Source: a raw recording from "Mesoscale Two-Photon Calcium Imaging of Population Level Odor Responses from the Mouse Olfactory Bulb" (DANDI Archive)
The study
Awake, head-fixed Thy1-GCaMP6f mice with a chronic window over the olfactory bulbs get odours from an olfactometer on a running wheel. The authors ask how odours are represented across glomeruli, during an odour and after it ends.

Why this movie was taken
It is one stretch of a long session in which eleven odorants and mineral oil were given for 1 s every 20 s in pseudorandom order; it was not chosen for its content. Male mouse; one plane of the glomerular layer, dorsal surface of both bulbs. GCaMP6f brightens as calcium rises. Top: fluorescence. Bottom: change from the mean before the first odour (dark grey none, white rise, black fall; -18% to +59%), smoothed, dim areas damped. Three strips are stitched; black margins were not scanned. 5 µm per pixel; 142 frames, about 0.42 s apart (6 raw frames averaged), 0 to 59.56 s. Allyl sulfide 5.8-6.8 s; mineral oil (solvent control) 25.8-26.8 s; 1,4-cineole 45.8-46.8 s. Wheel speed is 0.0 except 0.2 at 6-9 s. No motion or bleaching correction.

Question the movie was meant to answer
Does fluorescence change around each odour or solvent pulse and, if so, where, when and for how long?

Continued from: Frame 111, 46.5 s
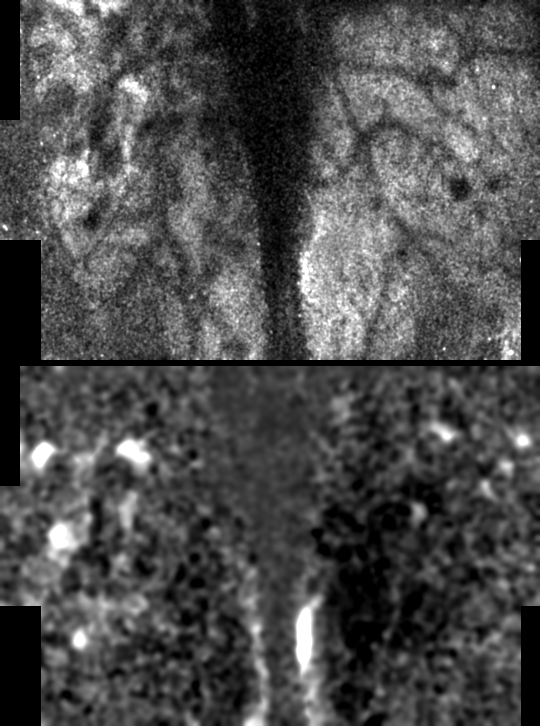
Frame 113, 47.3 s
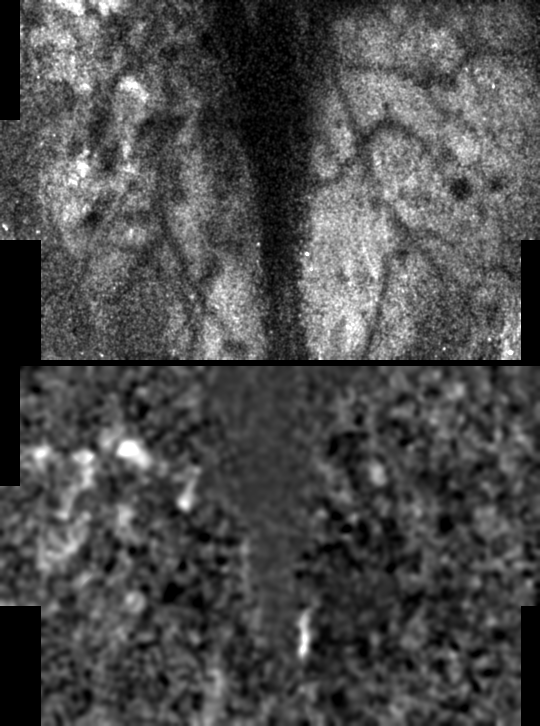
Odour-driven activity is already falling as 1,4-cineole ends, unlike the allyl sulfide response, which was still growing 0.4 s after its valve closed. The far lateral patch goes from about 147% to 120% at 46.9 s and 60% at 47.3 s; the small rear spot halves by 46.9 s and is near noise now, and the posterior patch breaks into a weaker haze. In the opposite bulb the far lateral spot drops to about a third within one frame and stays there at 47.3 s. The anterior patch alone holds its full strength, near 60%, with the chain behind it still at about 40%.

The odour-specific sites probably received a short receptor drive, ended by adaptation or interneuron inhibition. Their fall is no faster than GCaMP6f allows, and an allyl sulfide responder fell as steeply, so brevity does not count against them. The anterior tufts' persistence resembles the bursts, but a burst, odour drive or both could sustain them.

The midline streak thins as the brain shift eases; the new thin medial spot and arcs in the posterior group could be residual displacement, so I would not count them as recruitment.

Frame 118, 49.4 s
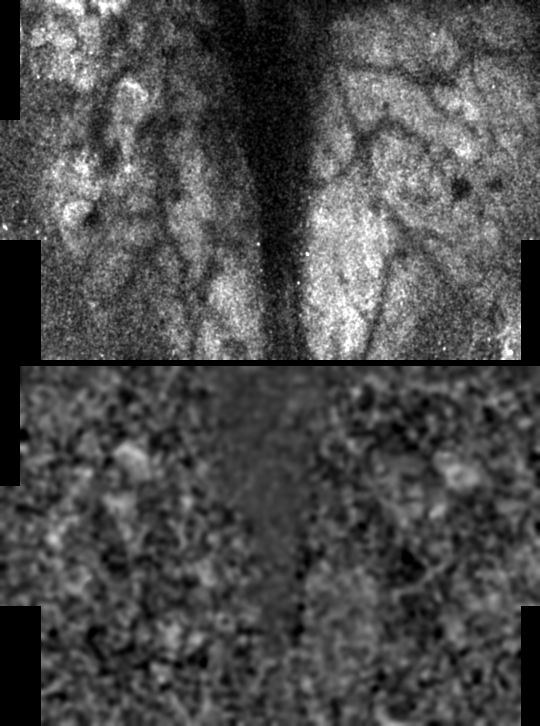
The anterior glomerulus outlasts the rest of the 1,4-cineole response, and this time it also outlasts its own earlier bursts. Its output neurons hold a plateau of 55-65% from 46.5 to 48.2 s, are still at about 50% at 48.6 s, and have sunk only to about half now, with the chain behind declining in parallel. The patch stays above half of its peak for about 2.9 s, against 0.8-1.7 s in the three odour-free bursts, which peaked early and decayed. A single burst is therefore a poor match; lingering odour drive, repeated sniffs or successive bursts would fit better, and one trial cannot separate them.

The opposite bulb shows two small spots: an anterior one strongest at 47.7 s and a posterior one beside a vessel, strongest at 48.2 s. Both are gone as compact spots by 48.6 s. They could be brief, late recruitment, but the brain is still settling: two similarly slanted streaks in the bursting bulb vanish together after 47.7 s.

The opposite bulb's new lateral patch at 49.4 s lies on a glomerulus that answered allyl sulfide late, so brief activity there is possible; the diffuse brightening and thin vessel-like line around it leave a slight plane shift open.

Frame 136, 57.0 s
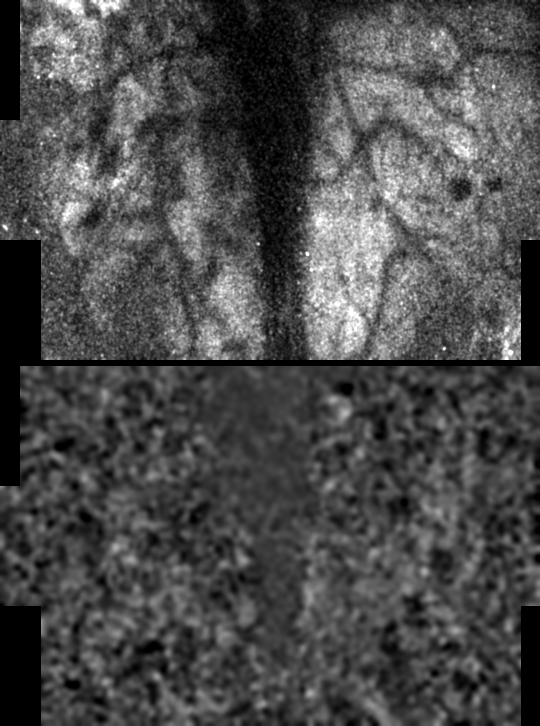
The bulb's output neurons settle back to rest after 1,4-cineole, but the strip does so slowly and in two steps. The anterior glomerulus declines from about 28% at 49.8 s to 22% at 51.1 s, still above noise, and reaches baseline only at 51.5 s. At 52.0 to 52.4 s it rises again, to about a third above rest, and the chain behind it joins at up to 30%; both are gone by 53.6 s. This is about half a burst in size, and the opposite bulb's lateral glomerulus does not take part. It could be a weak burst or another sniff acting on the same sensitive glomeruli. A fainter anterior flicker near 54.9 s barely exceeds noise.

The opposite bulb's lateral patch is lost by 50.7 s, while a neighbouring patch stays weakly raised until then and is gone by 52.0 s. Delayed, odour-linked activity is possible, but the earlier plane shift keeps this weak. The anterior medial spot now sits beside a dark one, suggesting displacement.

No full burst appears by 57.0 s, when both bulbs are close to baseline 10.2 s after the valve closed. Renewed activity so soon after the odour period makes a regular recovery clock unlikely. Neither lasting excitation nor suppression is evident.

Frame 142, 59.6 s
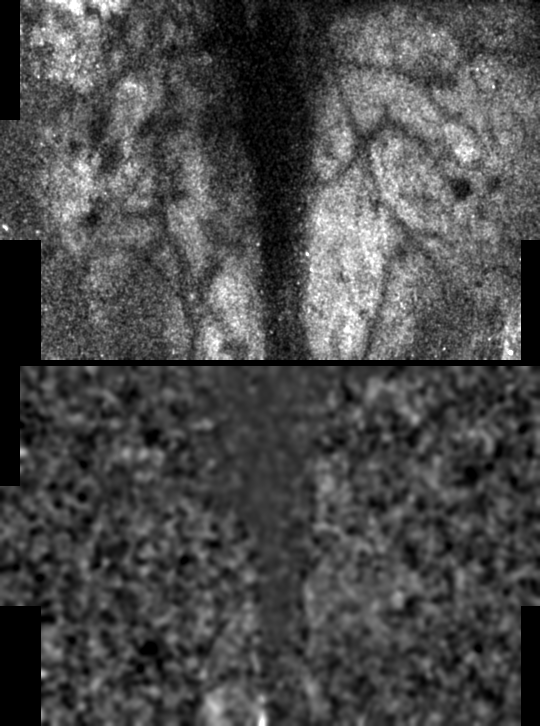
The bursting strip stays below burst level to the end of the movie, 13.1 s after its 46.5 s activity began. A faint patch recurs at its anterior glomerulus from 58.3 to 59.1 s, a little over 20% above rest, with weaker spots behind it at 58.7 s, and only traces remain now. It is weak but the two sites rise together, so it is probably real: a subthreshold version of the burst, or a weak sniff. Without a full burst near 58 s, the 11 to 12 s spacing is at best irregular.

A new patch at the posterior medial edge of that bulb comes with a bright midline streak. A small shift of brain or focus near the midline is therefore likelier than glomerular recruitment, especially in a single frame, although vascular spots elsewhere are unchanged. The opposite bulb's small spots at 57.4 and 58.3 s are too brief to count as responses.

Overall, allyl sulfide has the clearest odour-linked response and mineral oil none; 1,4-cineole has a briefer one at its own glomeruli in both bulbs, overlapping strip activity. Single trials cannot settle how much of that strip activity the odour caused.

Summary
In each glomerulus, sensory axons excite mitral and tufted cell tufts under interneuron control; Thy1-GCaMP6f mainly reports calcium in those output neurons. Allyl sulfide (5.8-6.8 s) raised calcium in a small set of glomeruli in both bulbs by 6.3 s, peaked at 7.2 s, and fell on average to about a third by 8.0 s, with an anterior strip in one bulb lingering near 45% until 8.9 s. With no odour present, that anterior glomerulus, the chain behind it and a varying number of neighbours burst at 10.6, 22.4 and 33.8 s, for about 2 s each time, and more weakly at 37.2, 52 and 58.7 s. The bursts were far stronger in one bulb, but a small lateral glomerulus of the other rose with each of the three large ones and at 37.2 s, which points to a shared input such as a sniff. Mineral oil evoked nothing clear. 1,4-cineole (45.8-46.8 s) raised its own lateral glomeruli in both bulbs, strongest at 46.5 s; the strip rose with them, plateaued to 48.6 s and faded by 51.5 s. Between events both bulbs rested near baseline.

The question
Yes for both odours, in single trials, and no for the solvent. For allyl sulfide, discrete glomeruli in both bulbs, including a medial responder in each, rose within about 0.5 s (to roughly 100-140%), peaked by 7.2 s, and had mostly faded by 8.4 s; the strip's part, from 7.2 s, could be spontaneous. For mineral oil, no glomerulus-sized change exceeded the resting range, apart from a one-frame spot beside a vessel at 26.2 s. For 1,4-cineole, a far lateral patch in one bulb (about 150%) and a small lateral glomerulus in the other (about 84%), clearly active in no other trial, rose by 46.0-46.5 s and were largely gone by 47.7-48.2 s. The strip stayed above half its peak until 49.4 s, longer than in any burst, so odour drive may have contributed. No convincing suppression or lasting after-response appeared. Each stimulus was given only once.

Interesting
1. A fixed set of glomeruli, mostly in one bulb but with a partner in the other, activates together without odour. Confident that it recurs and is bilateral; unsure of cause. The large onsets are 11-12 s apart, but the weaker events and the 7.2 s rise break any rhythm. Sniffs modulate bulb output without odour (PMC3610170), and similar odour-free multi-glomerular events appear in two other mice of this dataset, so a sniff, background odour or feedback seems likelier than abnormal tufts in this animal. Test with odour-free imaging, sniff recording, naris occlusion and silencing of feedback.

2. The strip outlasts its neighbours every time, and stayed above half its peak longest around 1,4-cineole (about 2.9 s, against 0.8-1.7 s in bursts). Moderately confident; one trial. In slices tufted cells do not excite one another (PMC8664379), so prolonged input or slow currents may sustain it. Test with faster imaging, local block of inhibition, and odours delivered at different delays after a burst.

3. The midline gap narrowed by about 30 µm at 6.3 and 46.5 s, during both odours but not mineral oil, and the opposite bulb's medial field, which dims then, also dims by 7-9% with each large burst. A sniff or startle may move the brain at these moments; inhibition or blood flow could also dim the field. Test with respiration and face video over many trials.

